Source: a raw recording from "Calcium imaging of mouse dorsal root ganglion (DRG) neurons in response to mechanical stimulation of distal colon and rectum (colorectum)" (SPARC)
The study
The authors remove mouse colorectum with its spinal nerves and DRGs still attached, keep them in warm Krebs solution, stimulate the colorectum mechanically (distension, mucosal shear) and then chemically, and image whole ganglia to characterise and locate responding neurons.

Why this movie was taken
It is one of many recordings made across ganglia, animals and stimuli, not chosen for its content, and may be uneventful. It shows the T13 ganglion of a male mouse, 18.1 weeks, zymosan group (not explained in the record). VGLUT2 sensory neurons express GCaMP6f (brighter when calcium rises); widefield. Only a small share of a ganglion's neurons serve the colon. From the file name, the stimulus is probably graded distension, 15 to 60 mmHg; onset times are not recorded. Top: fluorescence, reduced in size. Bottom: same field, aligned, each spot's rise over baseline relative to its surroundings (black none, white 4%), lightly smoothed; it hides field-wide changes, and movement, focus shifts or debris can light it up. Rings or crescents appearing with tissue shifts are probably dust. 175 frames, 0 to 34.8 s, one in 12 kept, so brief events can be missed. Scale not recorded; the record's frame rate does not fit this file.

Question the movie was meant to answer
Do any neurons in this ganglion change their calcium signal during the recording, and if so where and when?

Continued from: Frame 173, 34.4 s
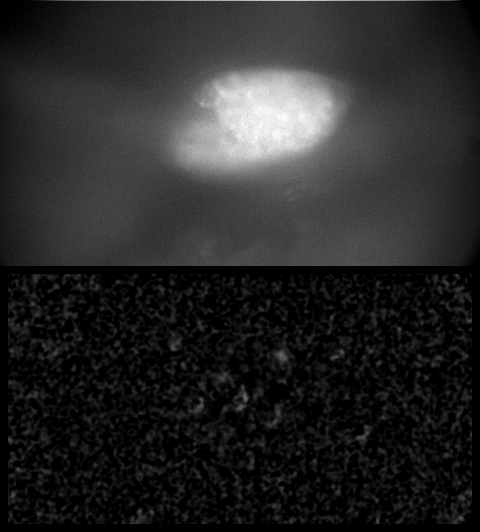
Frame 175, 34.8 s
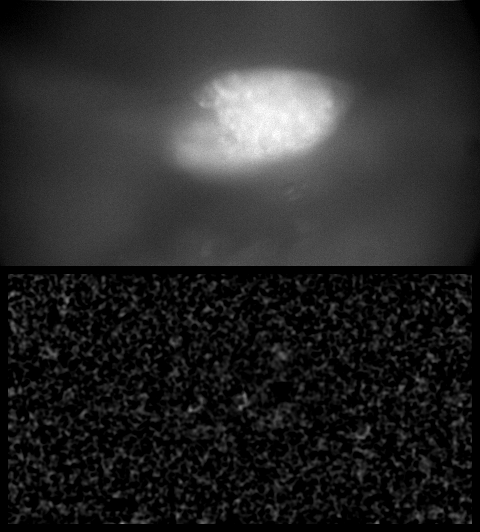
The fourth neuron holds its raised calcium to 34.6 s and may be starting to lose it at 34.8 s, where its spot is weaker and less compact. A brief spike burst with clearance beginning would fit. But the closing frame is noisier throughout, as the first was, so the recording ends before a true decline can be told from noise. The ganglion is still, and the dark patch nearby stays where the first neuron's early plateau was centred, so it marks lost signal there and not a bright and dark pair left by movement. The same spot brightens at the same late moment in the shear recording. That makes a real soma likely, but the shared timing is unexplained and could be linked to imaging, so this cell remains provisional.

The first and second neurons show no renewed rise, and the diffuse spot near the third neuron weakens toward noise.

Over the whole recording, the first neuron near 18 s and the second near 22 to 25 s give the strongest evidence of calcium responses. Their sparseness suits a small colonic population. The ganglion's four displacements probably mark four distension steps, but neither cell's firing follows their onsets, so neither can be assigned to distension.

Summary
In this dorsal root ganglion, spikes arriving from peripheral endings can invade the soma, open voltage-gated calcium channels and brighten GCaMP6f; clearance then dims it. Here most VGLUT2 neurons stay quiet while a few change separately.

The whole ganglion is displaced four times, at about 5.4–10.0, 12–16.3, 18.1–22.9 and 24.5–29.3 s, reaching about 0.2, 0.5, 0.7 and 1 cell width. Its other distension recording moves at nearly the same times, and its shear recording does not. These are probably the four distension steps (15, 30, 45 and 60 mmHg for 5 s each in a related preparation, PMC6513768), although pressure was not recorded.

The first neuron's site, near the middle, is raised from the start, before any displacement. It shows a transient at 9.6 s, fades by 16.4 s, rises strongly at 18.0–18.4 s and again at 19.4–19.6 s, and is lost in noise by 21.8 s. The second, about two cell widths away, rises from 21.8 s, stays high to about 24.8 s, then declines with small rises near 26.6 and 27.8 s. Both brighten again near 33 s. A third is active at about 15 s and at 23.4–26 s. Repeated spiking and clearance fit these courses. Movement explains the crescents and many diffuse patches.

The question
Yes: at least two neurons very probably change their calcium signal, and a third probably does. The first does so most clearly at 18.0–18.4 and 19.4–19.6 s, the second at 22.4–24.8 s. The first's main rise happens while the ganglion is still; the second's compact spot survives the slide at 23.0 s while the crescents collapse. The spots near the dim lobe at 15.2 and 24.4 s are at one site, which is also active in the shear recording. A fourth (33.2–34.8 s) is provisional, and a diffuse spot about one cell width from the third (from about 25 s) is unproven. Silence elsewhere is not established, since neurons may be deep, blurred or only briefly active.

No response follows the four probable steps. The first neuron rises before the third step and is quiet during the fourth; the second starts late in the third, continues after release and fades during the fourth. Both fire again about 3 s after the last. Ongoing or delayed firing fits better than simple stretch coding.

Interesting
1. The ganglion's movement may serve as a clock for the missing stimulus times. In the same ganglion's other distension recording, one cell rises about 1 s after the third displacement begins and falls after it ends, as a step-driven neuron might, though it does not repeat at the fourth. Moderate to high confidence that the displacements mark steps. Log pressure with each frame and test whether displacement predicts it across ganglia.

2. The first neuron's site may hold two overlapping cells. The early plateau and the later bursts are centred nearly half a cell width apart, and near 33 s the burst sits beside a patch darker than baseline, where the plateau was. The plateau also occurs in the first 8 s or so of the shear recording, so it does not need distension and may reflect ongoing firing or the start of illumination. Moderate confidence. Image the site at higher resolution, with a dark period before recording and with the nerve blocked.

3. The first and second neurons fire mostly late in, between or after the probable steps, and together near 33 s. They could respond to release or slow colonic contraction, or fire spontaneously, perhaps more so after zymosan. Low confidence. Repeat timed distensions, include recordings with no stimulus and saline animals, and probe the colon to test whether these cells innervate it.

